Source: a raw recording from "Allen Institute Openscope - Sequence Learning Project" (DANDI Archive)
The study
Head-fixed mice on a running wheel passively watch three 2 s natural movie clips (A, B, C) while two-photon microscopy images four visual cortical areas at two depths each. Training sessions repeat A-B-C for 50 min, then show random order for 20 min; random-order sessions precede and follow training. The study asks whether cortical neurons come to predict a learned sequence, and whether this is common to several areas.

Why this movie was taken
One of many recordings across areas and training days, not chosen for its content. Awake female mouse 686385 (Cux2-CreERT2;Camk2a-tTA;Ai93), with three earlier training sessions, 37 min into this one (repeats 374-384 of 500). Area LM, 260 µm deep. GCaMP6f in upper-layer excitatory neurons brightens when a cell fires. Left: fluorescence. Right: dF/F against each pixel's median in this clip, black 0% to white +36%; flickering speckle is noise. 142 frames, about 0.42 s apart (4 raw frames averaged), 0-59.26 s; 1.17 µm pixels; motion-corrected, smoothed. Clips change every 2 s without gaps: A at -1.2 s, B 0.8, C 2.8, A 4.8, and so on. Recorded running speed is 0 until about 48 s, then 9, 20, 17 and 50 cm/s (3 s means).

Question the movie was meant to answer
Which cells, if any, change brightness, when, and does this relate to the clips, their order or running?

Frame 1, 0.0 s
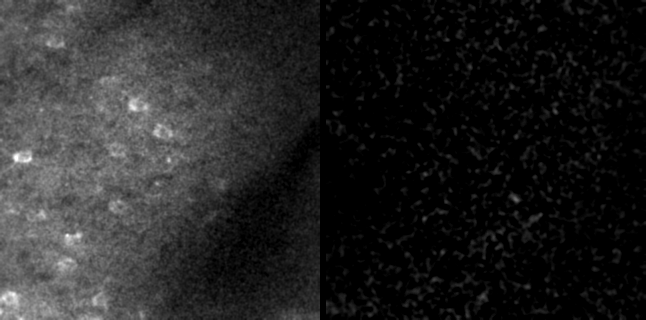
The tissue is upper-layer cortex in LM, a higher visual area that receives input from V1, thalamus and other cortical areas. Its excitatory neurons fire when this input, shaped by local inhibition and behavioural state, brings them to threshold. Spikes open voltage-gated calcium channels, and calcium entering the soma binds GCaMP6f, which brightens quickly and fades over several hundred milliseconds; each frame therefore reports recent firing rather than single spikes. In other work, upper-layer visual neurons fire sparsely and selectively, and locomotion changes their gain.

After three training sessions and hundreds of repeats today, a cell could be driven by features of one clip, by its expected place in A-B-C, or by arousal and running, or could be firing spontaneously. Only responses that recur at the same point of the 6 s cycle would favour the clips, and a fixed order alone cannot separate clip content from prediction.

Now clip A is in its second half and the mouse is still. About a dozen somata stand out as rings, because the indicator fills cytoplasm but is largely excluded from the nucleus. Their brightness reflects expression and resting calcium as well as activity. The dF/F shows only speckle and no convincing soma-shaped rise, so the visible population is near baseline. The dark diagonal band, where no cells can be judged, is probably the shadow of an overlying blood vessel.

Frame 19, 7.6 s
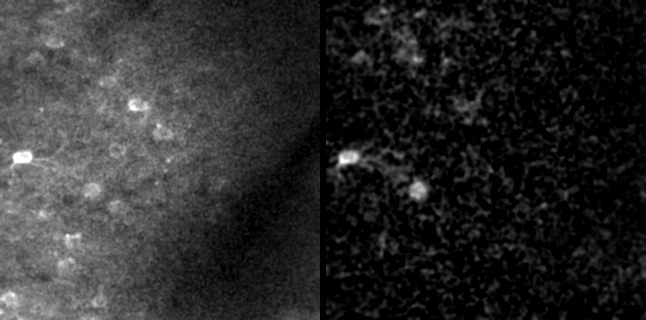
One neuron fires at several points of the cycle, and a second now joins it in a strong burst. A round soma, almost invisible at rest, brightened by about 22% at 3.4 s, 0.6 s into C, and was near baseline by 4.2 s. It rose again at 6.7 s, late in A, and is equally bright at 7.6 s, 0.8 s into B. In other work, V1 neurons answer a movie in several well-timed but variable episodes (PMC8397750), so features in more than one clip could drive it; spontaneous firing is also possible. Its near-invisibility at rest is a reminder that silent cells can go uncounted.

The brightest resting cell, at the field's edge, begins to rise at 7.1 s and now saturates, with its fine neurites lit. Calcium has therefore risen beyond the soma, probably because a burst of spikes propagates back into the dendrites. Other cells fire alone: a dim upper cell at 5.0 s and a resting ring near the top at 5.5 s, both early in A.

The neuropil, a mix of many axons and dendrites, also brightens by 2-3% now and did so at 1.7 s, in both cases 0.8-0.9 s into B. Shared input during B is a first candidate. Most ring-shaped somata barely change. The mouse is still, so running is not the cause.

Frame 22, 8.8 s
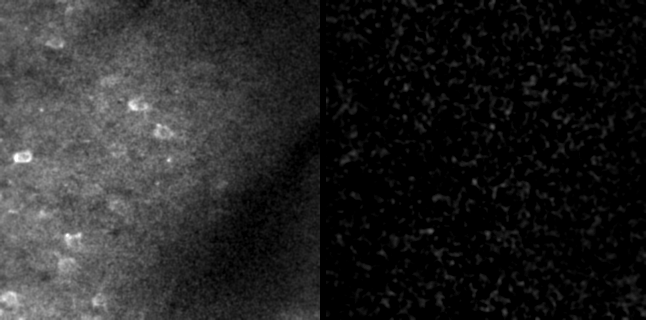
The burst ends and the visible population returns to baseline as clip B ends. Once spiking stops, pumps and exchangers in the plasma membrane and ER clear the calcium and GCaMP6f releases it. The round neuron is faint by 8.0 s and indistinguishable from noise by 8.4 s, as are the upper patches, so their firing was probably one brief event. The diffuse neuropil rise fades over the same second.

The edge neuron lasts longer. Its neurites fade first, as expected if thin processes with more membrane per volume clear calcium faster, though a weaker signal also sinks into noise sooner. Its soma falls by 8.0 s, is about as bright or slightly brighter at 8.4 s, then is near rest at 8.8 s. Passive decay should not pause, so a few later spikes are likely, although a slight shift at 8.0 s could mimic the dip. A neuron low in the field rises faintly at 8.0 s and is gone by 8.4 s.

These cells did not fire throughout the clip. A brief feature in B could have driven them, as could a spontaneous event; recurrence near 13.6 s would favour the feature.

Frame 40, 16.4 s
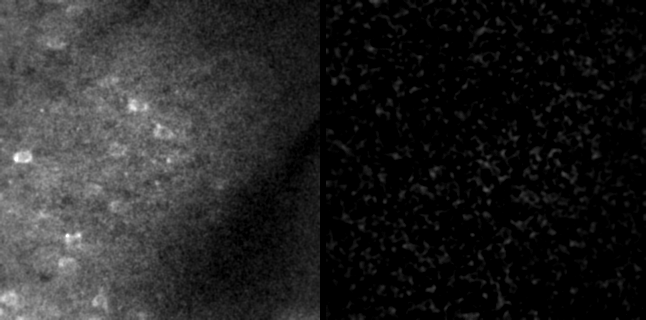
The round neuron fires again in both B and C, so its activity now recurs at similar points of successive cycles. It rose at 9.2 s, 0.4 s into C, then moderately through 13.0-13.9 s, early in B, fell to baseline at 14.3 s and rose afresh to about 21% at 15.6 s, 0.8 s into C. With 3.4 s, that makes three successive C clips answered within 0.4-0.8 s of onset. Drive by clip features is now more likely than chance, although its strength varies and expected place in the sequence remains an alternative.

Other neurons fire with it in B. A cell at the lower border rises from 13.0 s and is very bright by 13.4 s; one upper cell peaks at 13.4 s and another at 13.9 s. The first upper cell also glowed weakly at 7.6 s, so it too may be B-linked. The edge neuron stays at rest, so its earlier burst is not reliable. The lower-border cell rises once more at 16.0 s, in C.

At 12.6 s, late in A, thin neurites light up near the lower border with no clearly active soma. They may be dendrites or axons of out-of-plane cells. All somata are near baseline by 16.4 s, and the mouse is still.

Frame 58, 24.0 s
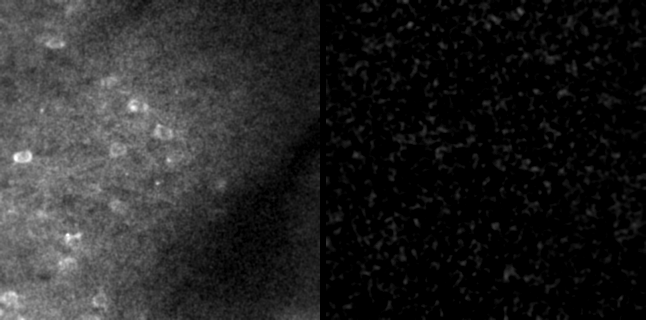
Single neurons fire in turn, and two of them keep to a place in the cycle. The round neuron gives its largest burst yet at 21.4 s, about 59% at 0.6 s into C with neurites lit, and is at baseline by 22.7 s. This is its fourth successive C response at nearly the same delay, as a reliable clip feature, or a learned place in the sequence, would produce.

The cell at the lower border rises at 19.8 s, 1.0 s into B, its second successive B, though it also rises at 23.1 s, early in A, so it is not confined to B. One upper cell that fired in the previous B rises weakly at 19.3 s; the other does not.

A neuron beside the vessel shadow fires in A at 17.2 s and then harder in B, near 60% at 19.3-19.8 s, each time with a thin process alongside that is probably its dendrite carrying spike-driven calcium. It was quiet in earlier cycles, so clip drive alone does not explain it. A neuron lower in the field fires with it at 17.2 s, 0.4 s into A, and again weakly at 23.1 s, 0.3 s into the next A, a first hint of an A link. The mouse is still.

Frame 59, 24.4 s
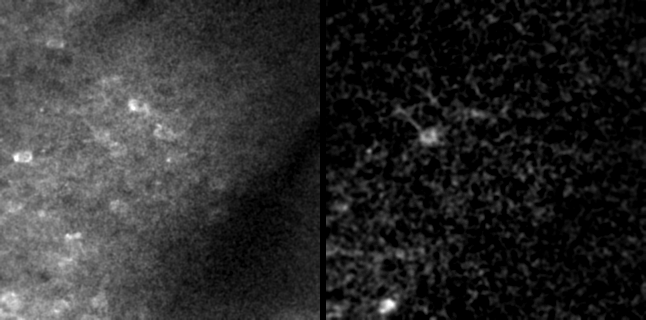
Late in clip A, 1.6 s after its onset, two neurons that were indistinguishable from background at 24.0 s appear active. One, in the upper middle of the field, shows a ring of raised signal around a darker nucleus and thin branches running up from the soma. These are probably dendrites filled with calcium by back-propagating spikes. The other, toward the lower border, is more compact and brighter. It lies well away from the border cell that fired at 13.4 and 19.8 s, so it is a different neuron and says nothing about that cell's B link.

The neuropil around the resting cells brightens by 2-3%, as much as in B, which could reflect many weakly active dendrites and axons. However, several resting rings dim or blur in the same interval, so a small depth shift may have contributed to the diffuse rise, and perhaps to the cells' appearance; a decay over the next second would support firing. The wheel is still, so running is not the cause.

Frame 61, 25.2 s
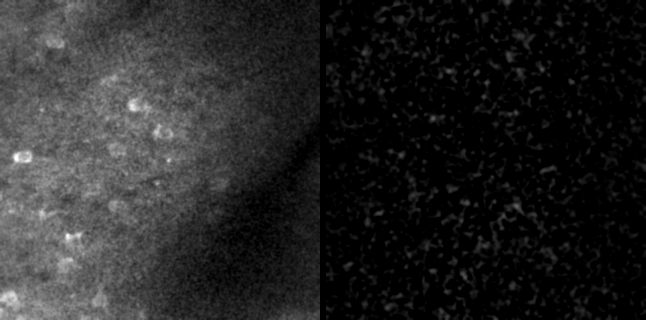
The two late-A signals vanish too quickly to count securely as firing. Both somata and the thin branches were clear at 24.4 s, but by 24.8 s the lower cell and the branches are lost in noise and only a faint patch remains at the upper cell, gone by 25.2 s. After a few spikes GCaMP6f might fade almost this fast, but the diffuse neuropil signal falls over the same frames, and resting rings in the lower field that were blurred at 24.4 s are sharp again. A brief depth shift that brought neighbouring cells and a dendrite into focus is therefore at least as likely; their resting indicator would give the same ring and branches.

Clip B began at 24.8 s, and 0.4 s in, no soma responds clearly and the neuropil is at baseline. Earlier B events mostly came 0.5-1.2 s after onset, allowing for the delay of visual drive and for GCaMP6f to brighten, so the test is still ahead. The mouse remains still on the wheel.

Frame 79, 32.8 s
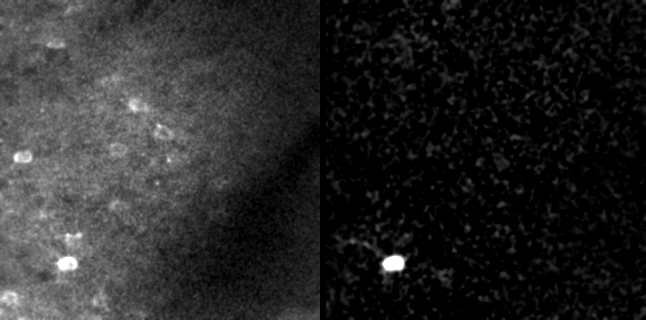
Activity now repeats with the clips, in several neurons at once. At 25.6-26.1 s, 0.8-1.3 s into B, the round neuron, the lower-border cell, a mid-field ring and two neighbouring lower-field neurons all rise while the neuropil brightens by about 2%. At 27.3 s, 0.5 s into C, the round neuron fires alone, its fifth successive C. At 29.4 s, 0.6 s into A, the mid-field ring fires strongly with neurites lit, and one of the lower neurons joins it, its third successive A. The next B brings another shared rise at 31.5-31.9 s.

That last burst is dominated by a lower-field neuron that was silent in the first four B clips and only moderate at 25.6-26.5 s. From 31.5 s its soma and several dendrites are very bright, and the soma stays near the top of the display range at 32.8 s, as C begins, so it probably kept spiking with calcium spreading into its dendrites. Growing from one B to the next, it is a new B candidate.

These delays after onset suit visual drive. Response size varies from cycle to cycle, as in other movie recordings (PMC8397750), and the fixed order cannot say whether image content or expectation sets the timing. The mouse remains still.

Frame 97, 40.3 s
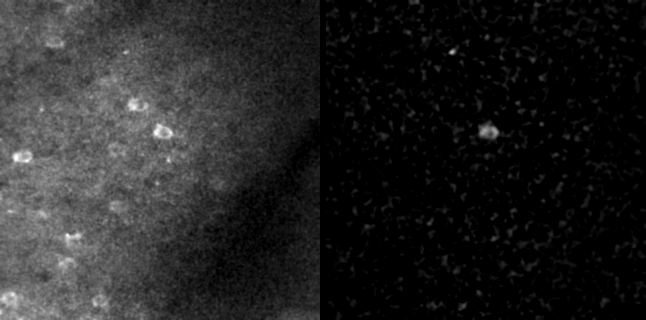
Two neurons now look linked to different clips. A lower-field neuron fires 0.5 s into A at 35.3 s, by about 33% and with diffuse neuropil brightening around it, its fourth successive A. Its neighbour, the large B responder, fires in a third successive B. As that cell's earlier burst ends, calcium is cleared: the soma holds through 33.6 s, then drops to near baseline by 34.5 s. It fires again at 37.8 s, 1.0 s into B, dips, rises to about 21% at 38.7 s and has nearly faded by 39.1 s. Two peaks within one clip suggest two short bouts of spikes. Both are much weaker than the last burst, so the drive or the cell's excitability varies.

The round neuron shows no clear rise at the expected points of the two C clips, ending its run of five, so that response is not fixed either. Features of a clip and expected place in the sequence remain inseparable.

Other neurons take turns. A corner cell rises modestly at 36.6 and 38.7 s. A mid-field ring fires at 39.9 s, 1.1 s into C, and is still active at 40.3 s; it also brightened faintly at 34.0 s, near the same phase, so a C link is tentative. A tiny bright spot above may be a neurite or bouton. The mouse remains still.

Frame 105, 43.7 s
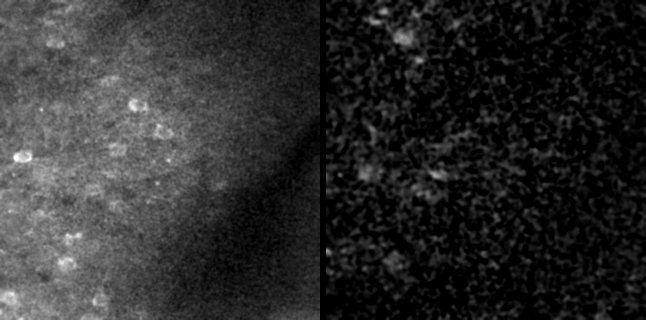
Firing stays brief and sparse across the change from C to A, then a weak, widespread rise follows in B. The mid-field ring is near rest by 40.8 s, so its late-C firing was short. The tiny spot above it peaks then, joined by a thin process to a second spot, while a faint soma-sized patch brightens nearby. This is probably calcium in a dendrite or axon. Since the spot was already lit at 40.3 s, the onset of A did not start it. It fades over about a second, outlasting the patch.

The lower-field neuron that fired in the last four A clips is silent in this one, so its drive fails at times. The B candidate beside it rises only faintly at 41.6 s, in A, close to its noise, and again at 43.7 s.

At 43.7 s, 0.9 s into B, the neuropil brightens by about 2.5%, with several upper and middle patches. The same rise came at this point of most earlier B clips, so it is best read as shared B-driven input to many fine axons and dendrites. In other work neuropil responds to visual stimuli more reliably than nearby somata (PMC5519560). The vessel shadow brightens less in absolute terms than lit tissue, as scattered fluorescence would. Recorded running is still zero.

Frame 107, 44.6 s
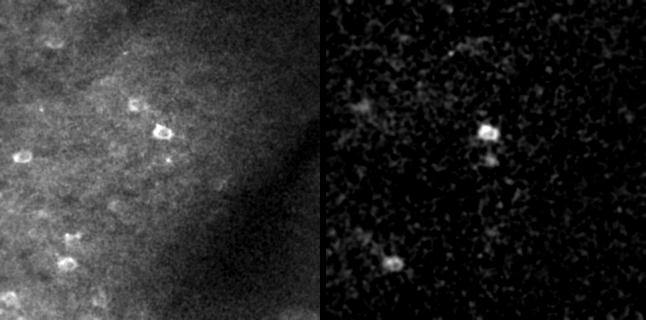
One mid-field neuron fires a burst in the second half of clip B, while the weak, widespread rise of early B subsides. Its ring is near rest at 43.7 s but saturated by 44.1 s, 1.3 s into B, with a short thin process lit beside it, probably a dendrite carrying spike-driven calcium. The process is lost by 44.6 s while the soma stays bright. If this is the ring active late in C, firing before C begins weakens that tentative link.

The lower-field B candidate stays faint until 44.1 s, then brightens clearly to about 18% at 44.6 s, 1.8 s into B. This is its fourth successive B with activity, but at a later phase than before, so drive by one fixed feature is less likely; several features within B, or variable excitability, would fit better.

The neuropil falls from about 2.4% to under 1% within 0.9 s, and the upper patches fade with it. This is the time course expected if a brief, shared volley early in B set off calcium in many fine processes and then stopped. The mid-field cell's burst starts as that shared signal wanes, so it is not simply a copy of it. The mouse is still.

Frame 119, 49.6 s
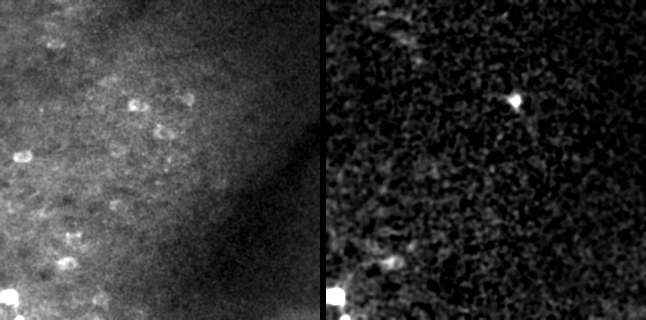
As running begins, a few neurons fire strongly and the neuropil rises beyond anything seen at rest. Before that, the mid-field cell had nearly faded by 45.8 s, then rose weakly at 46.2 s, 1.4 s into C, and the lower-field neuron linked to A fired at 47.5 s, 0.7 s into A, by about 26%: its fifth response in six A clips.

The corner cell is the first to change with running. It rises at 47.9 s, reaches about 23% at 48.3 s, late in A and around the recorded start, dips at 48.8 s, then saturates at 49.6 s, 0.8 s into B. Its first rise therefore precedes B. A neighbour at the lower border joins it, and the B candidate is active in a fifth successive B. An upper soma toward the vessel shadow, inconspicuous at rest, appears at 49.2 s and saturates at 49.6 s.

The neuropil gains about 4%, more than the largest resting B rise, while quiet rings brighten only as much as the tissue around them. Arousal or running may therefore be adding to the usual B input across many axons and dendrites. The rise is strongest in lit tissue, but movement could contribute. In other work LM neurons are modulated by running in both directions (PMC8967903).

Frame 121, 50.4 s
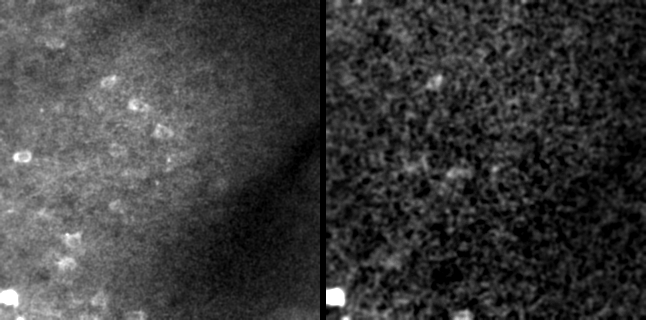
While the mouse runs through the second half of clip B, the neuropil signal reaches its peak but somatic firing stays confined to a few cells. Diffuse fluorescence climbs from about 4% to nearly 7% by 50.4 s, close to three times the largest resting rise and outlasting the usual B volley. Most resting rings keep their sharpness, so a shift in depth is not the obvious cause. Widespread axonal and dendritic drive from arousal or running is plausible; some brightening in the vessel shadow, where scattered light collects, means other contributions cannot be excluded. Quiet somata rise no more than the tissue around them.

The corner cell stays saturated through 50.4 s, 1.6 s into B, so it is probably still spiking, or carrying calcium from a large burst. The lower-field B candidate has fallen by 50.0 s, so its strongest firing was brief.

An upper mid-field soma appears as a ring at 50.0 s and is brighter at 50.4 s, while nearby rings change little, so firing is likely. The cell cut by the lower border, active in several resting B clips, rises strongly at 50.0 s, 1.2 s into B, and is dimmer by 50.4 s. The upper soma toward the vessel shadow drops from saturated to weak within 0.4 s, as after a short burst.

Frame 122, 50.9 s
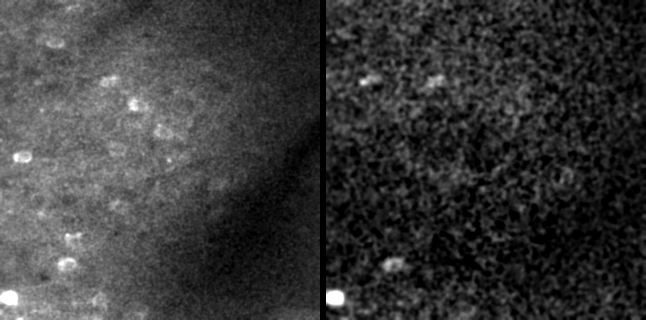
As clip B gives way to C, the active cells change again while the neuropil stays high, at about 6%. C has been on for only about 0.1 s, too short for visual input to reach LM and for GCaMP6f to brighten much, so this signal probably reflects late B, running or ongoing activity, not a response to C.

The corner cell stays saturated, more than a second after its rise at 49.6 s, which favours sustained firing. The upper mid-field soma holds its signal, so its late-B firing is now more convincing. A small patch appears to one side of it, where no ring is obvious at rest; this may be a previously silent neuron or one moved into focus.

The lower-field B candidate brightens again, to about 12% above its surroundings, after fading at 50.0-50.4 s. It also had two bouts in one B clip earlier, so renewed spiking late in B is plausible, although slight movement could add to it. The cell at the lower border fades. Quiet rings stay no brighter than the neuropil around them, so the persistent rise lies mainly in fine processes rather than in a general increase of somatic firing.

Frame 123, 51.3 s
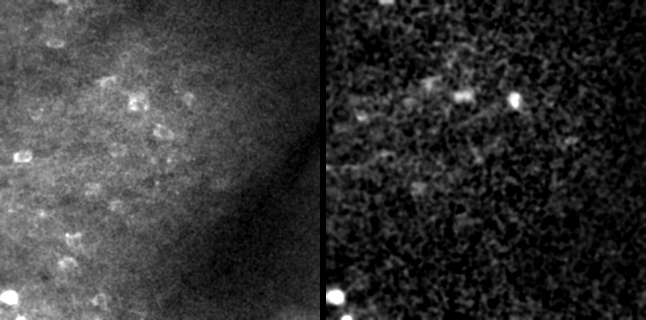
Half a second into clip C, with the mouse running, the active set changes again. The upper soma on the vessel-shadow side, which fired at 49.6 s in B, saturates once more. Firing in two different clips soon after running began, after a quiet minute at rest, points to running or arousal more than to one clip, though C could have driven this burst. The neighbour of the corner cell at the lower border also rises again; the other border cell, active at 50.0 s, is back at baseline.

The corner cell remains saturated 1.7 s after its rise, now in C, so its activity is not confined to B; repeated spiking under running-related arousal is plausible.

The round neuron rises faintly, at the same 0.5 s into C as in its earlier run of five, so its C drive may not be lost. A weak patch also appears to one side.

Weaker changes are less secure. A bright lobe appears just above the brightest upper mid-field ring, while the ring itself does not brighten; it may be an overlapping cell or brief movement. The B candidate falls to baseline. The neuropil eases from its peak but remains near 5%, still well above its resting rises.

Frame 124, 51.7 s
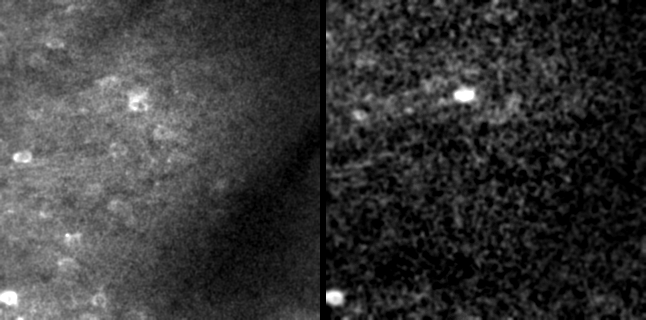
While the mouse runs, 0.9 s into clip C, somatic activity narrows to a few cells, and brief tissue movement may account for some of the change. The strongest rise is in the lobe just above the brightest upper mid-field ring, now saturated, while the ring itself stays near its usual brightness. Calcium in one soma should brighten the whole ring, so a second neuron overlapping its upper edge may be firing, or a shift may have displaced part of the image. Diffuse signal is raised most in a band at the level of this cell, as a jolt during part of the scan might produce, and rings there blur.

The soma on the vessel-shadow side falls from saturated to a diffuse trace, as it did after its burst in B. It has now appeared twice at the same place, which favours a real neuron firing briefly, though not one selective for C.

The corner cell remains bright 2.1 s after its rise but has begun to dim, consistent with slowing spiking. Its neighbour at the border fades. The neuropil is still raised by more than 5%, so the running-related rise persists in fine processes while quiet somata do not exceed it.

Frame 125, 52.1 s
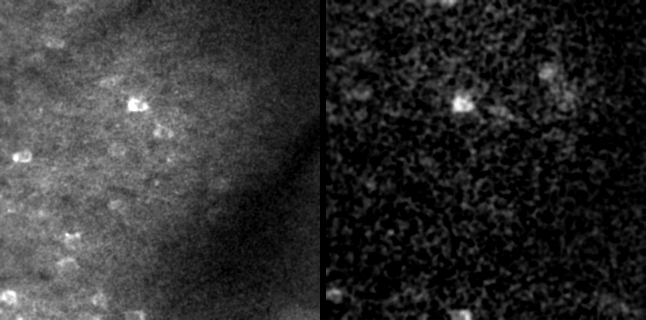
The brightest upper mid-field neuron is now the best candidate for firing, 1.3 s into clip C, while the corner cell's long burst subsides. The signal now covers its whole ring, lower half included, by about 20% above its surroundings, as expected if calcium has risen throughout one soma. At 51.7 s the rise sat above the ring in a frame with other signs of movement, so either a displaced image of this cell or a second, overlapping neuron could explain it. One event during running does not establish a C response.

The corner cell falls to a faint signal 2.5 s after its rise, consistent with spiking having stopped and calcium being cleared. The cell cut by the lower border, last active at 50.0-50.4 s, rises again; it is not the corner cell's neighbour, which flickered at 51.3 s, so the two border cells fired at different moments rather than one appearing and vanishing. Faint patches near the vessel shadow lack a clear ring.

The neuropil falls by half in one step, to about 3%, so the widespread rise that came with running is subsiding although the mouse is still moving.

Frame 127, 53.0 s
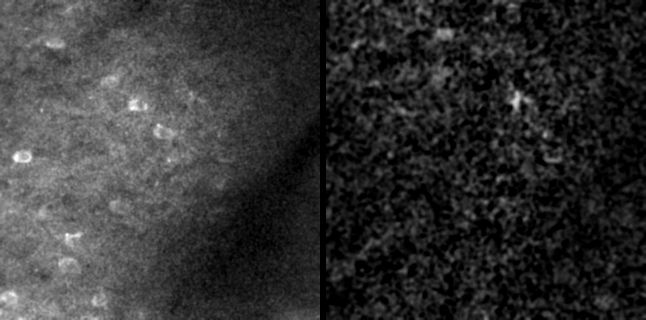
The active set collapses as clip C ends, and the first frame of A brings no clear somatic response. The upper mid-field neuron falls from saturated to a faint haze by 52.5 s, 1.7 s into C, and is at baseline by 53.0 s. GCaMP6f can fade this fast after a short burst, so brief firing remains plausible. The lower-border cell fades in the same frame, and a tissue shift may have contributed.

At 53.0 s a small branched structure appears on the vessel-shadow side of the upper mid-field rings. It lies where a soma fired at 49.6 and 51.3 s, so it is probably the same neuron, weakly active again, with a dendrite in view. Rising in B, in C and now as A begins, that cell does not follow one clip; it fits running or arousal better. A has been on for only about 0.2 s, and a focal change could still shape what is seen.

The corner cell stays quiet, supporting the end of its burst. The neuropil, down to about 2.5% at 52.5 s, recovers to 4% in this frame, so the diffuse rise that came with running is fading unevenly rather than smoothly.

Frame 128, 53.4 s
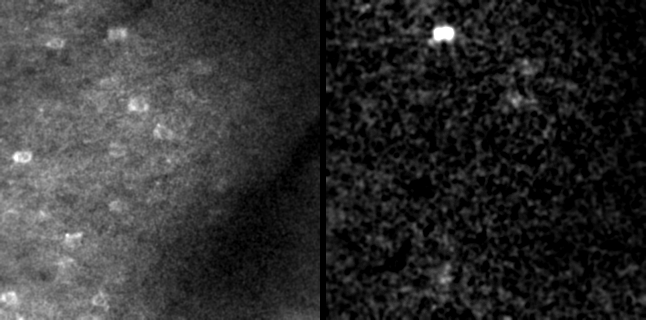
One neuron near the upper edge of the field fires strongly 0.6 s into clip A, while most of the population stays quiet. Its soma was a faint patch at 53.0 s and is now saturated, up about 50%. In raw fluorescence it goes from barely visible to one of the clearer cells, with a darker nucleus between bright cytoplasmic lobes. A nearby resting ring changes only slightly, so a spike burst is more likely than a depth shift alone. The faint signal 0.2 s into A leaves little time for clip-driven calcium, so firing may have begun with late C, running or ongoing activity. It is at the position of the second upper cell that fired at 13.9 s, in B, and gave no such burst in the A clips between, which argues against selectivity for A.

The lower-field neuron linked to A rises modestly at the same moment, by about 10% above its surroundings, near its usual delay, so that link seems to survive running.

The branched structure softens into a dim patch, and some rings lose outline, so weaker changes remain insecure. The neuropil is still raised by about 3%, well below its peak near 50.4 s.

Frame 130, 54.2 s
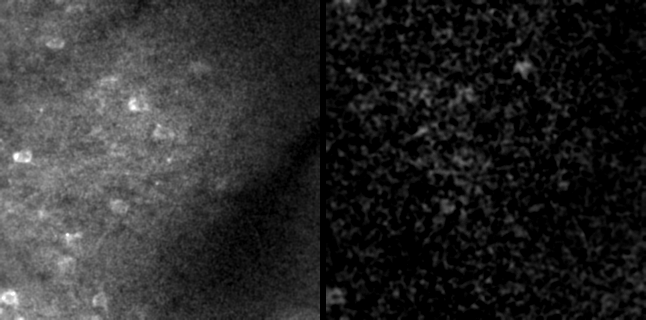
The upper-edge neuron's burst ends within clip A, and no other cell takes over convincingly. Its soma drops from saturated at 53.4 s to moderate at 53.8 s and is lost in noise by 54.2 s, 1.4 s into A. This graded fall over about 0.8 s fits spiking that stopped early, followed by calcium clearance, and supports the firing interpretation. The cell also disappears from raw fluorescence, as expected for one barely visible at rest, although defocus could hasten the loss. The A-linked neuron's small rise has already gone by 53.8 s.

A neighbouring resting ring rises modestly for one frame, at 53.8 s. Several quiet rings sharpen in that same frame and one is lost by 54.2 s, so a focal shift explains this at least as well as a few spikes. A faint patch toward the vessel shadow persists weakly, and the corner cell regains only a weak outline; neither is secure.

The neuropil sinks from about 3% to 1.5% although the recorded running is faster than during its peak. The widespread rise therefore looks tied to the onset of running or arousal rather than to speed.

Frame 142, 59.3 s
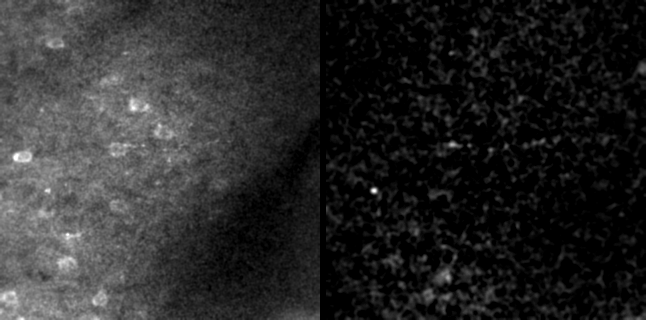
Somatic firing stays sparse through B, C and the start of A, and the neuropil returns to baseline even as running reaches its fastest, about 50 cm/s. The widespread rise near 50 s therefore did not follow speed; a transient at the onset of running fits better.

Several neurons still fire briefly. At 54.6 s, late in A, a cell toward the vessel shadow, an upper patch and the corner cell rise together, with the lobe above the brightest mid-field ring; some of this may be movement. At 55.5 s, 0.7 s into B, a cell at the top edge fires strongly, by about 30%, and is gone by 55.9 s. The corner and lower-border cells rise modestly late in B, the border cell outlasting the clip, while the lower-field B candidate is silent until the last frames of B and only faint then. At 57.2 s, early in C, an upper mid-field cell, the shadow-side soma and the edge neuron rise together.

The A-linked neuron brightens weakly again at 59.3 s, 0.5 s into A. Tiny structures are also clear: an upper spot saturates late in C and almost vanishes by 59.3 s, when another spot lights up with a beaded line beside a quiet mid-field ring. These are probably axonal boutons or thin dendrites, possibly of out-of-plane cells, although movement into focus remains possible.

